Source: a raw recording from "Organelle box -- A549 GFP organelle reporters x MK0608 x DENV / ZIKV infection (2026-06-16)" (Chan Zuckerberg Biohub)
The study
Live human A549 lung adenocarcinoma cells carrying a GFP organelle marker and an mCherry virus reporter are filmed with or without dengue or Zika virus, and with MK-0608 (an inhibitor of viral genome replication) or its solvent DMSO.

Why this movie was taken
It is one of 16 fields of well D4 (Zika virus plus MK-0608, 30 uM). Companion wells with this marker are uninfected with DMSO, uninfected with drug, and Zika with DMSO; fields of one well may overlap and are not independent replicates. Top left: GFP-SEC61B (endoplasmic reticulum), a maximum projection that may not span the cells' whole depth. Top right: label-free phase, one plane. Bottom left: mCherry pAL17, a Zika translocation sensor; from general knowledge, such sensors are anchored in the endoplasmic reticulum and move into the nucleus once cut by the viral protease. Bottom right: merge, GFP green, mCherry magenta. Spinning-disk confocal, 0.353 µm per pixel, gamma 0.7, fixed contrast; bright parts can saturate. Only 4 frames, at 0, 6, 12 and 18 h after the first; filming began a few hours after virus was added, dose not given. Cells can move, divide or detach unseen between frames. Bleaching, drift and focus are uncorrected.

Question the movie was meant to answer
In cells given Zika virus and MK-0608, do the sensor's location and the endoplasmic reticulum's appearance change over 18 h, in which cells and when, or do they stay the same?

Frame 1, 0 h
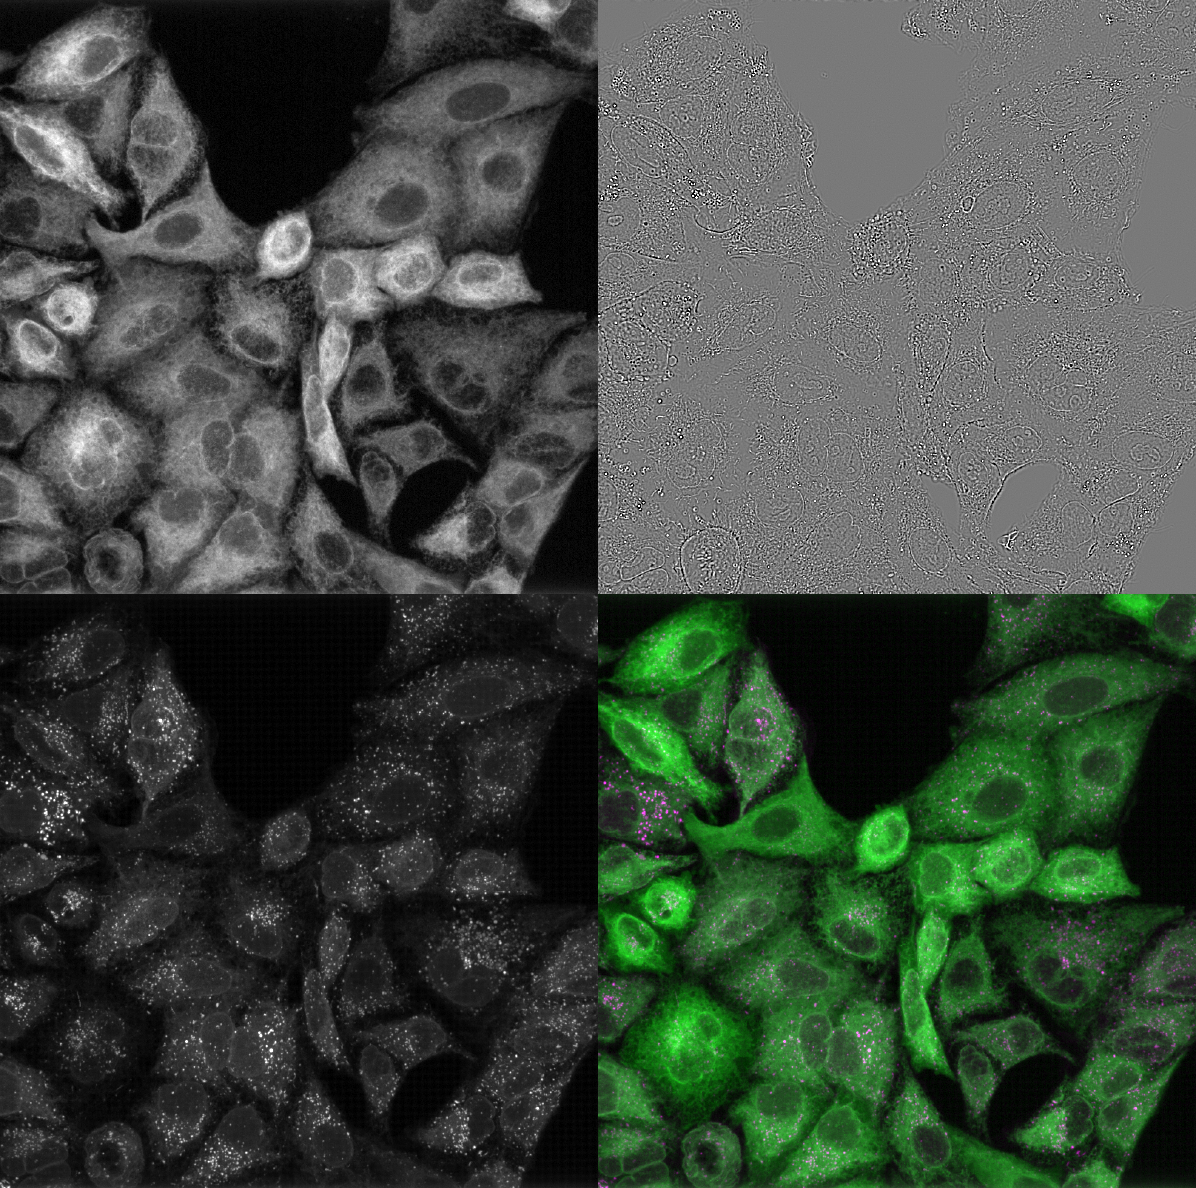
These A549 lung carcinoma cells carry their endoplasmic reticulum (ER) as one continuous membrane system, from the nuclear envelope out to the peripheral network. SEC61B belongs to the channel that passes new proteins into it. From other work, Zika virus translates its genome on this membrane, its NS2B-NS3 protease cuts the viral polyprotein there, and replication remodels the ER into vesicle packets, often massed beside the nucleus. The sensor should stay on the ER until that protease releases mCherry to the nucleus. MK-0608, a nucleoside analogue, blocks viral RNA synthesis but not translation of incoming genomes, so the test is whether too little protease accumulates to trip the sensor.

A few hours after virus addition, the cells show no clear sign of sensor release. Nuclei are mostly as dim as or dimmer than the surrounding cytoplasm in mCherry, with faint nuclear rims consistent with ER anchoring. The bright mCherry puncta, often perinuclear, are probably lysosomes, where mCherry resists degradation; uninfected wells have them too, so they do not report virus. SEC61B marks nuclear rims and a fine, spread network. A few cells, such as a large lower-left one, already have denser ER beside the nucleus, as some uninfected cells do, but no cell has a sharply bounded mass. Brightness varies between cells, highest in compact ones, probably reflecting expression and thickness. Spread cells border open gaps, several appear binucleate, and one rounded cell at the lower edge, its ER pushed aside around a central mass, is probably in mitosis. This is a baseline; infection itself cannot be judged yet.

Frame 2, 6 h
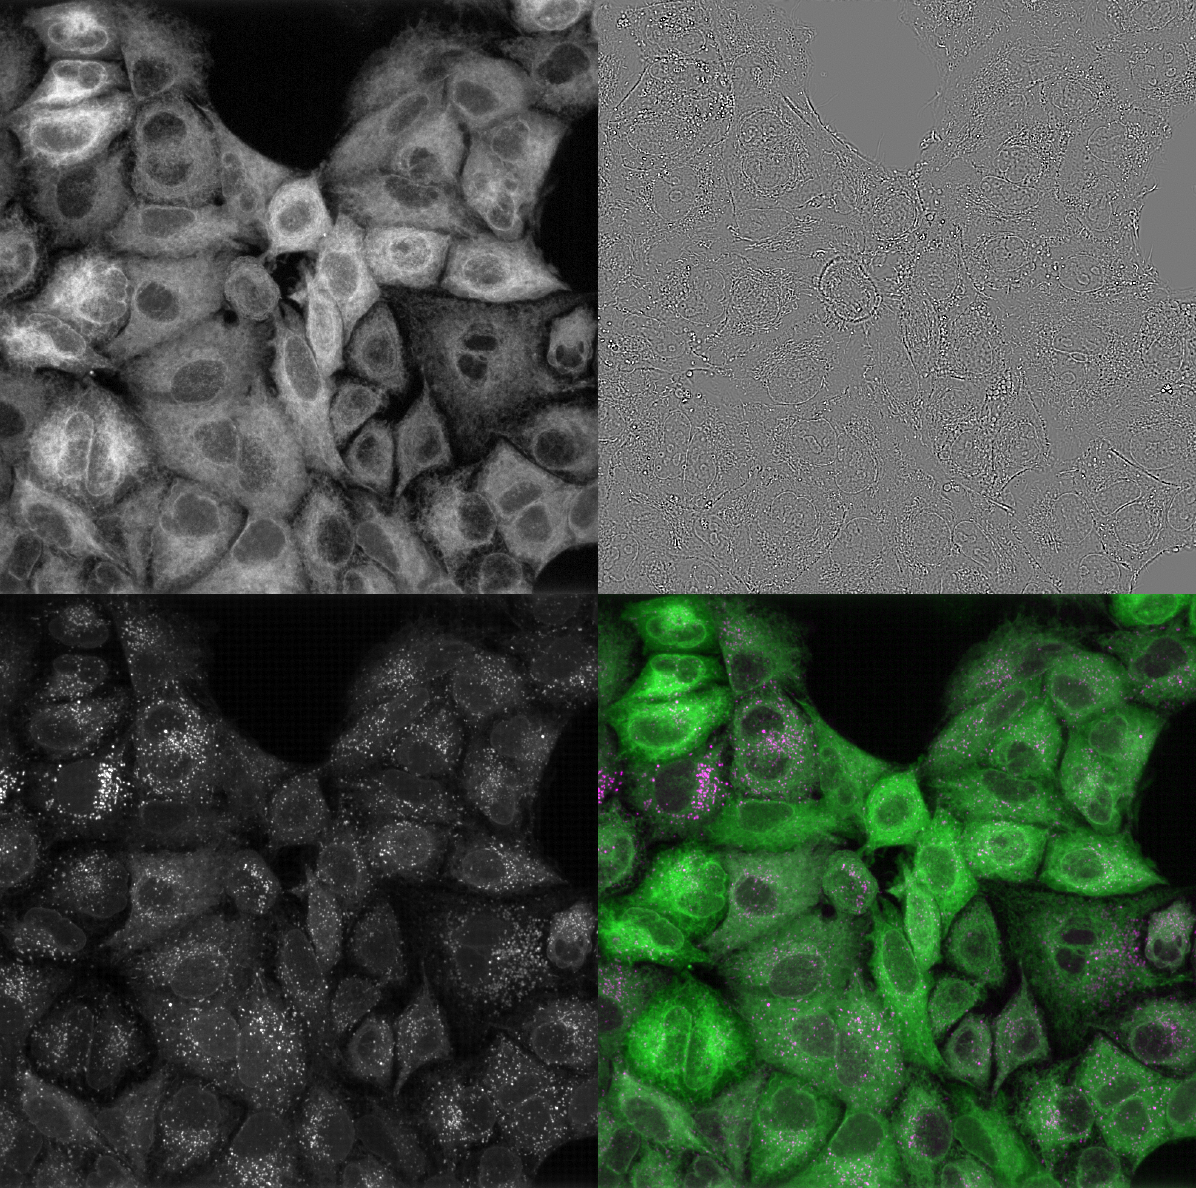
The sensor still appears to be held on the ER after six more hours. In mCherry, most nuclei remain no brighter than the cytoplasm around them, including in the cell with the brightest puncta, and the large binucleate cell's nuclei are no more filled than at 0 h. Puncta persist and cluster beside nuclei, consistent with the lysosomal reading. SEC61B still marks nuclear rims and a spread network. The brighter ER flanking the paired nuclei of one large cell, or of two cells pressed together, was already dense at 0 h, and its sensor has not entered either nucleus, so this is probably thickness rather than viral remodelling. Two compact upper-left cells now have dense ER lying against lobed or indented nuclei, also without sensor release; this could be early remodelling or simply crowding.

The clearest change is motility: cells shift and reshape, fill the lower gap and advance into the upper one, which argues against gross toxicity. More nuclei border the upper gap, by migration or unseen division. One central cell has rounded up and lacks a distinct nuclear rim in SEC61B, so it is probably in mitosis, though losing adhesion is possible. At this same time the Zika wells without drug already hold a few sensor-filled nuclei and more dense ER patches, so a working replication block fits, but fewer infected cells here would fit too.

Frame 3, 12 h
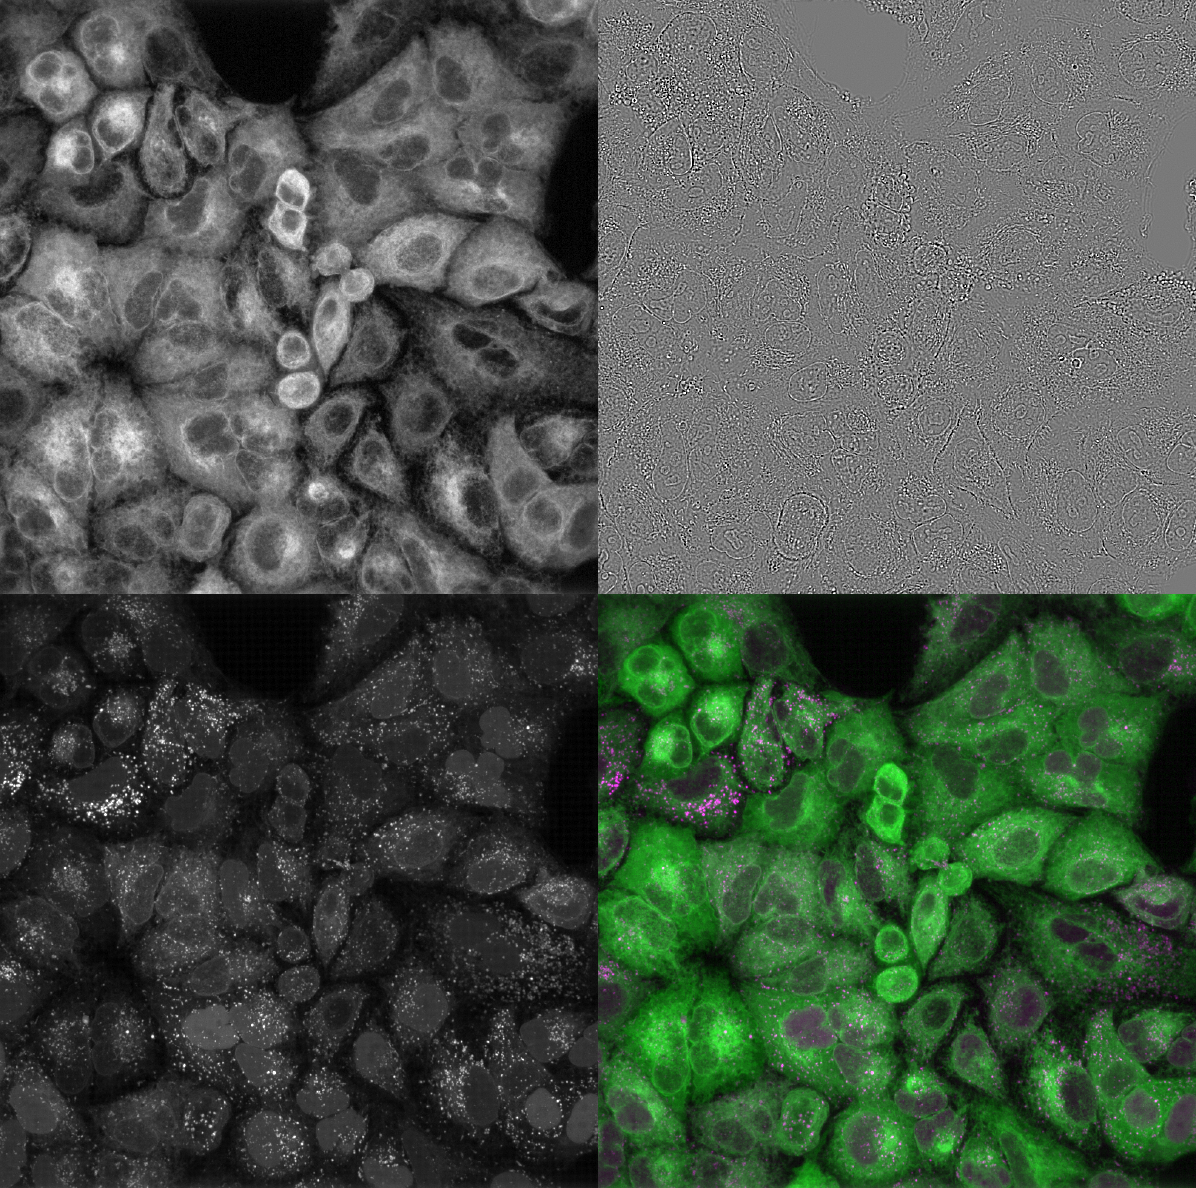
The sensor has now entered nuclei in a subset of cells, which suggests viral protease activity despite MK-0608. In mCherry, the lobed nucleus of a large lower-central cell and several nuclei toward the right and lower edges now fill evenly and outshine their cytoplasm, while many neighbours keep dim nuclei and ER-like rims. Complete suppression, left open at 6 h, is now less likely. Uninfected wells, with or without the drug, show no such filling at this time, so the release depends on virus. The Zika wells without drug have far more filled nuclei by now, so the drug probably slows the process. Incomplete inhibition or slow cleavage by protease from incoming genomes could explain what gets through.

SEC61B forms dense patches beside nuclei, some indented or crescent-shaped, and more often than at 6 h. In a cell near the right gap and some lower cells, such patches accompany filled nuclei, consistent with viral ER remodelling. Several compact upper-left cells have patches without clear nuclear filling, so crowding or thickness may contribute, or ER gathering may come first.

The cells keep dividing: a rounded cell near the lower edge holds two separated masses in phase, as in anaphase, and small, rounded paired cells in the centre are probably recent daughters, although detachment remains possible for those.

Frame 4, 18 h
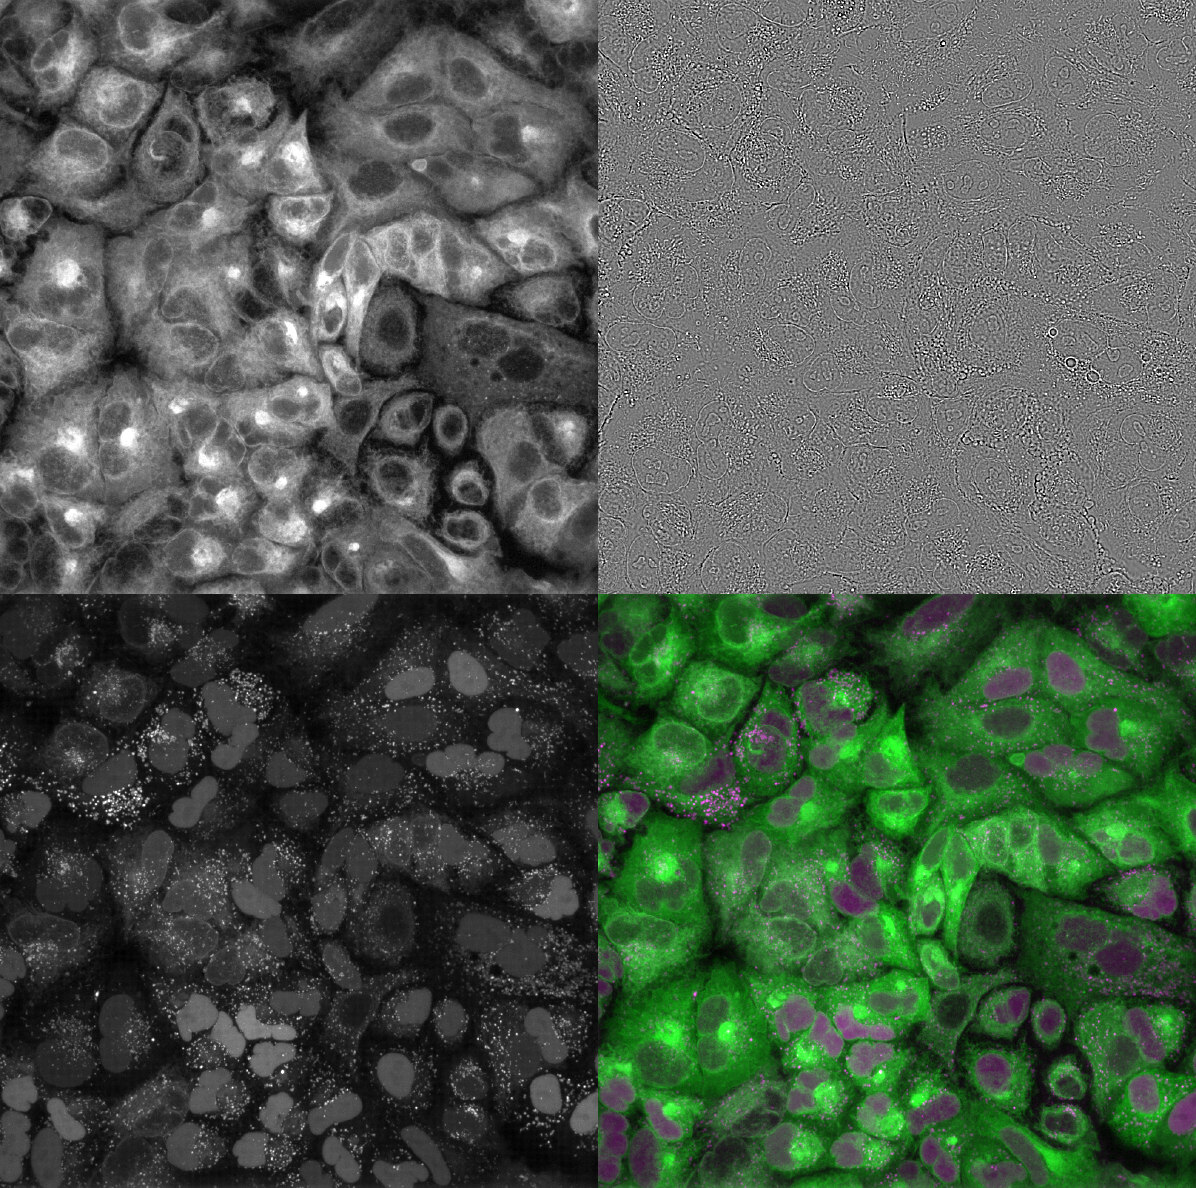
Sensor release has spread to many more cells, so whatever is cleaving it has not been stopped by MK-0608 over 18 h. Evenly mCherry-filled nuclei now include a crowded lower-central group, cells by the former right gap and two upper-right nuclei that barely outshone their cytoplasm at 12 h and now exceed it more than fourfold. The large binucleate cell's nuclei have also filled. Uninfected wells still show no filling, while the Zika wells without drug looked at least this advanced by 12 h, so the drug seems to delay rather than prevent release. Late arrivals could be slow first infections or second-round spread.

SEC61B has condensed into compact juxtanuclear masses, often indenting lobed nuclei and about twice as numerous as at 12 h. Equally crowded uninfected cells do not form them, which supports viral ER remodelling. Three left-hand cells with masses have nuclei that look dim only because they carry little sensor: these nuclei are about four times brighter than their cytoplasm, so release has happened there too. Coupling is looser the other way, since the binucleate cell and two upper-right nuclei have filled without a compact mass. The binucleate cell also has round vacuole-like voids, with larger phase rings than at 12 h. Some cells still retain the sensor on the ER, among them upper-left cells with only loose ER patches.

Cells have closed the upper and right gaps, and the central rounded pairs are gone, probably respread. Several lower-right cells look shrunken, perhaps stressed.

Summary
These A549 cells carry a sensor anchored on the ER, the membrane where Zika virus makes its protease and, from other work, gathers ER into perinuclear replication compartments (PMC10754076, in HeLa cells). Protease cleavage should free mCherry to enter the nucleus. MK-0608 blocks genome copying, not translation of incoming genomes.

At 0 and 6 h the sensor stayed outside nuclei, and SEC61B marked a mostly spread network and nuclear rims. By 12 h a subset of cells, including a large lower-central cell with a lobed nucleus, had evenly mCherry-filled nuclei, and some ER had gathered into juxtanuclear patches. By 18 h many more nuclei had filled, notably in a crowded lower-central group, and ER in many cells had condensed into compact masses, often indenting nuclei. Other cells still held the sensor on the ER. This sequence fits rising protease activity and ER remodelling despite the drug. Meanwhile the cells moved, closed the gaps and kept dividing, with mitotic-looking cells at 0, 6 and 12 h, so most remained healthy; several lower-right cells looked shrunken at 18 h.

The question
Both change, but not in every cell. The sensor remained outside nuclei at 0 and 6 h, entered a subset by 12 h and many more by 18 h. Dense ER masses found by automatic counting went from 8 and 11 to 19 and then 37 in this field. The 6, 12 and 18 h frames show this best; six-hour gaps hide exact onsets and prevent tracking of many cells.

The companion wells say what this field alone cannot. Uninfected fields, with or without drug, show no nuclear filling over 18 h and ended with only 4 to 6 ER masses, so both changes depend on virus. Zika fields without drug had widespread filling and 34 to 46 masses by 12 h, so MK-0608 appears to delay the response by roughly one frame interval rather than prevent it; another field of this well behaved the same. This rests on one well per condition. In Vero cells 11 uM of the same compound almost completely blocked viral antigen (PMC4862633), so the escape here is notable, but dose, timing and cell type differ.

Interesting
1. At 18 h sensor release and ER condensation are only partly coupled. The large binucleate cell and two upper-right nuclei have filled without a compact mass. By contrast, three left-hand cells with masses have released their sensor too: their nuclei are dim only because they express little, and exceed the cytoplasm about fourfold. Cleavage may need less viral protein than condensation does. I am fairly sure of the pattern, not its cause; loose patches without release in upper-left cells leave the order open. Test: frequent imaging, then staining for NS3 and double-stranded RNA.

2. Filled nuclei cluster at 18 h around the region where a lower-central cell was positive at 12 h, though others fill elsewhere. This could mean local spread, division of infected cells or shared susceptibility. Confidence is low from one field. Test: lineage tracking, with neutralising antibody added after entry.

3. The binucleate cell has round voids in its ER at 18 h, matching ring-like structures in phase, where smaller rings were already present beside its nuclei at 12 h. They could be ER-derived vacuoles, reported in Zika infection (PMC6971992), or lipid droplets. I am moderately sure of the voids, unsure of their identity. Test: lipid-droplet and endolysosomal dyes, plus electron microscopy, in all four conditions.

